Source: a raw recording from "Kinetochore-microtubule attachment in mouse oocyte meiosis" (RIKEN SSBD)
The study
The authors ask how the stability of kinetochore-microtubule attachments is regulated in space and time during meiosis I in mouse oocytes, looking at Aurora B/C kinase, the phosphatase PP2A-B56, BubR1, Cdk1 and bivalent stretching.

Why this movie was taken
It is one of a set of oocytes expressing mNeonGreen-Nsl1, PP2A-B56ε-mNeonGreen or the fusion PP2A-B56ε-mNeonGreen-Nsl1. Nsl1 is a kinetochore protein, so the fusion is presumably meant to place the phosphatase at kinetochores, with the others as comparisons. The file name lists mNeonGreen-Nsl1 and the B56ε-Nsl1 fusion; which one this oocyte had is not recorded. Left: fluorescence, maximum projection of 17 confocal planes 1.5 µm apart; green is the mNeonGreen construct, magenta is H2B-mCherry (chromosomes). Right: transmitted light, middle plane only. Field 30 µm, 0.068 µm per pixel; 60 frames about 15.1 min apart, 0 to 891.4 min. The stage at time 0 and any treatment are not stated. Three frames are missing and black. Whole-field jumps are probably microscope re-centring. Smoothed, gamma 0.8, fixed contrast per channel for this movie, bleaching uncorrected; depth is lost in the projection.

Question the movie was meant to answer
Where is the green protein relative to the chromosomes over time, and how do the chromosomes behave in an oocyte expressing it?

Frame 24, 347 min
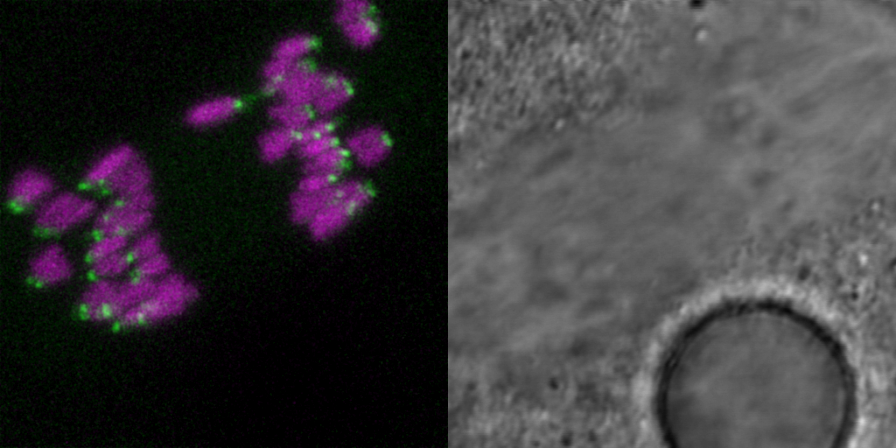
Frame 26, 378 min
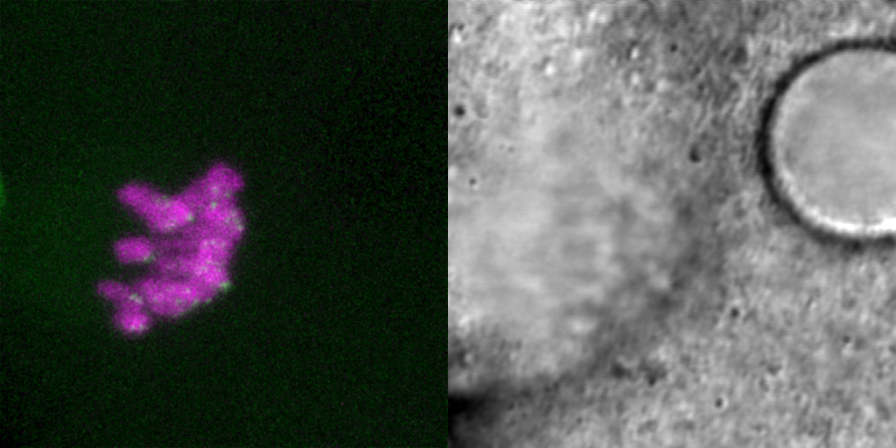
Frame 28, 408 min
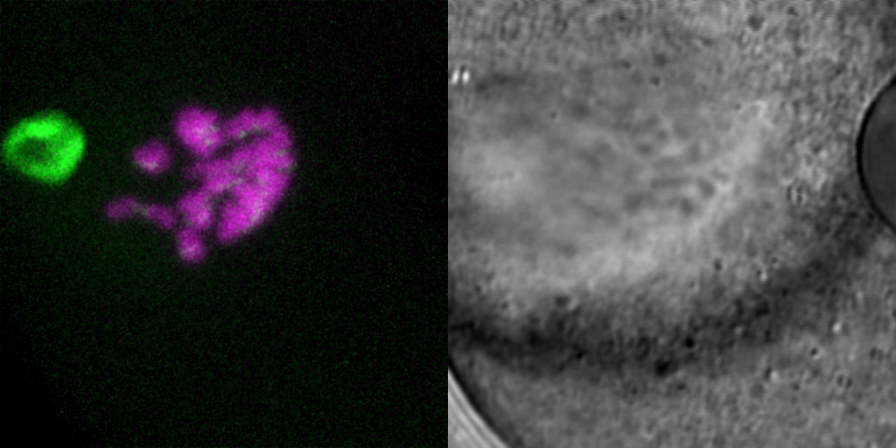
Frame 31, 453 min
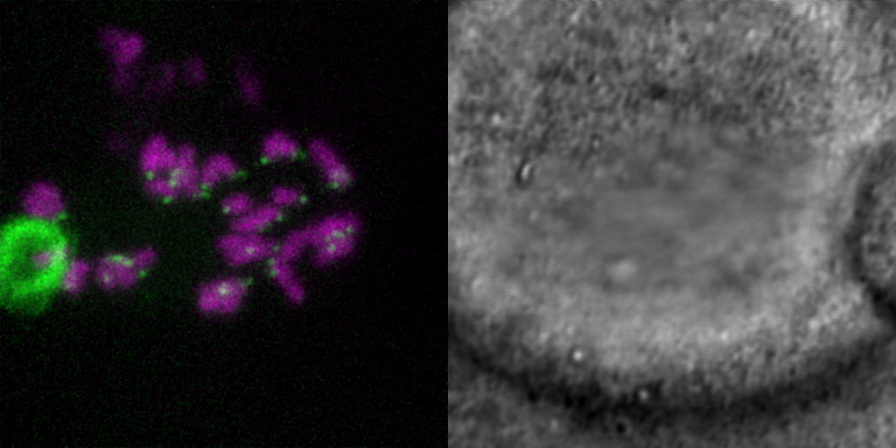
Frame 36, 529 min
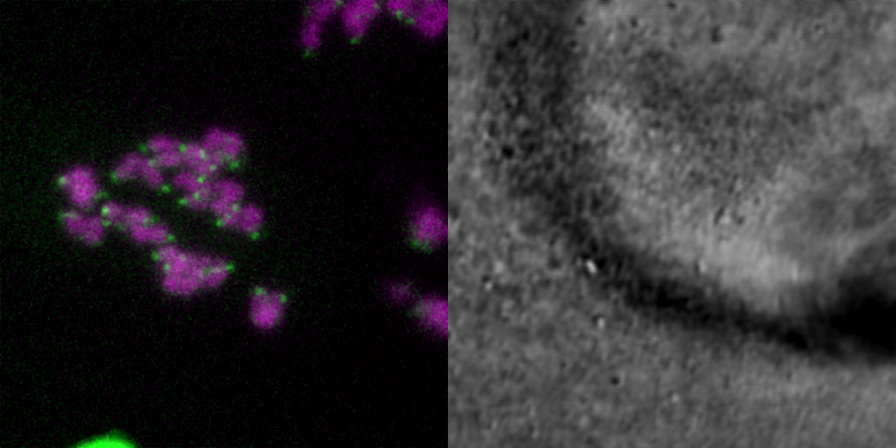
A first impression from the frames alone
The construct loads a chromatin-free midzone array that becomes a bright hollow ring, probably a meiotic midbody. Seen: a wide H2B-free streaky array at 363 min (earlier note). From 393 min there is one hollow body about 5 µm across, far brighter than any kinetochore focus in this movie. It stays bright while kinetochores reload (423-499 min), parts from the chromosomes, and its rim is still visible at the field edge at 529 min. Known: PP2A-B56 acts at the anaphase central spindle in other cells, while Nsl1 is a kinetochore protein. Inference: two independent pools exist, kinetochore and midbody. The phosphatase half of a fusion could be responsible, which makes this a possible clue to the unrecorded construct. If it is Nsl1 alone, midbody enrichment would itself be unexpected.

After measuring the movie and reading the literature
Kinetochore reporter also seen at probable oocyte midbody
In one of four filmed mouse oocytes, a green reporter meant for chromosome attachment sites also appeared on a plate of bars beside the separating chromosomes and then on a bright hollow body about 5–6 µm wide, seen for about 2.3 hours and probably the midbody; two of the other three showed only much fainter bodies, and which reporter each oocyte carried is not recorded.

Two tests this claim needs cannot be run here: a midzone or midbody marker, and the construct key. What follows separates what was seen from what is inferred.

When homologous chromosomes part in an oocyte, microtubules left between them bundle into a midzone and are squeezed into a midbody at the base of the polar body. The green protein was designed for kinetochores. In L22 at 347 min the space between the chromosome sets is empty of it (0.08 of a kinetochore focus). Fifteen minutes later a chromatin-free plate of bars, many doubled, stands at the left edge of the field. It peaks at three times the kinetochores of that frame, though those have dimmed; against metaphase kinetochores it is about equal. After one frame out of view, a hollow body 5-6 µm across is present. It stays bright for 106 min while kinetochores reload, parts from the chromosomes, and is last seen at 529 min. Red there is at bleed-through level, so it is not DNA.

The observation is confirmed in 1 of 4 oocytes, with limits: the plate-to-body change was not filmed, one chromosome set was out of view, the body is often clipped or saturated, and two frames did not show rim above core. Projection hides depth but cannot make the signal.

Midzone then midbody is the best reading (about 80%): MKLP1-GFP films of mouse oocytes show the same order and place.

The sister movies cut against the second half of the claim. L2 and L5 also have chromatin-free bodies about 5 µm long in the oocyte/polar-body cleft, but faint: 0.4-0.6 of a kinetochore in L2 (frames 45-47) and 0.2-0.3 in L5, against 1.2-1.8 in L22. L5 is time-matched near 150 min after anaphase; L2 is not. L9 shows none, but its chromosomes left the field. No array was seen in L2 at the matching frame. So the body is probably not an all-or-none mark of one construct; strength might be, on one oocyte.

Is the phosphatase responsible? B56 moves to the central spindle in worm oocytes and mitotic cells, and L22 entered anaphase about 60-120 min sooner after envelope breakdown than the other three. That is one oocyte, with unknown construct and dose and separate contrast per movie. I hold it at about even odds; binding or trapping of Nsl1 is not excluded.

The source paper could not be read. Given MKLP1 at mouse oocyte midbodies and B56 at central spindles elsewhere, this is a new case of a known kind. Scoring midbody/kinetochore ratio by construct would decide it.

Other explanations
1. One construct in all oocytes, with differing expression, view or timing (30-35% as the account of why L22 is brighter). For: faint bodies in L2 and L5. Against: about 150 min after anaphase L22 is 1.36 x KT and L5 0.2-0.3 x KT; one pair only, per-movie contrast.
2. mNeonGreen-Nsl1 alone, trapped or bound at the midbody (15-20%). For: the file name allows it. Against: discrete bars before a compact body exists. No test separates it from B56.
3. Aggregate, vesicle or debris (about 10%). For: smooth bright body; L5 has compact 1-2 µm green spots (frames 33-38); L2's oval appears late. Against: stage-locked onset, bar plate, ring.
4. Chromatin or shed kinetochores (<3%): red at bleed-through level; visible sets keep their foci.
5. Imaging artefact (<2%): present in nine frames through several field jumps. A maximum projection cannot create the signal or a dark centre, but it can superpose objects at different depths, so position relative to chromosomes is known in xy only.

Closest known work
Nearest opened: PMC10654508, mouse oocyte meiotic midbody; MKLP1-GFP at the midzone at anaphase I, then ring plus cap, then between egg and polar body. Same cell, order and place; different protein, and no B56 or Nsl1 in passages read. 
PMC7787666 (opened): C. elegans oocyte PP2A scaffold and two B56 subunits on the anaphase I central spindle through BUB-1. Same phosphatase and stage; other species, no lasting midbody body in passages read.
PMC7108865, PMC7041678 (opened): cite Bastos 2014 for KIF4A-PP2A-B56 at the mitotic central spindle; Bastos (PMC4274259) is not in the collection.
PMC6398977 (opened): B56 isoforms at centromere or kinetochore in HeLa; no midzone data in passages read.
PMC13336412 (opened): MIS12 in mouse oocytes; no midbody statement found.
PMC10979585 (abstract only): KIFC3 moves from centromeres to midbody in mouse oocytes.
PMC7072534 (opened): oocyte PP2A-B56 review; no midzone or midbody hits.
Left as new: a B56ε/Nsl1 reporter at the probable mouse oocyte midbody, strong in 1 of 4 oocytes.

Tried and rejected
- Scan for green-without-red objects: returned mainly kinetochore and cytoplasm edges, and printout was cut before L5; replaced by boxes and segmentation.
- Chromosome-arm green/red ratio as a ruler (L22 0.145; others 0.04-0.08): channels scaled per movie, not used.
- L9 frame 30 and L2 frame 29 as negatives: rejected, L22 has no array at that stage either (0.08).
- L5 spots (frames 33-38) as midbody: compact, 1.5-1.8 µm, wandering. L5 frame 37 segmentation merged with other signal, dropped.
- L2 frames 48-51 include neighbouring chromosomes; frames 45-47 used for ratios.
- First draft said 'at least 2.5 hours'; the body itself is seen for 136 min. Corrected.

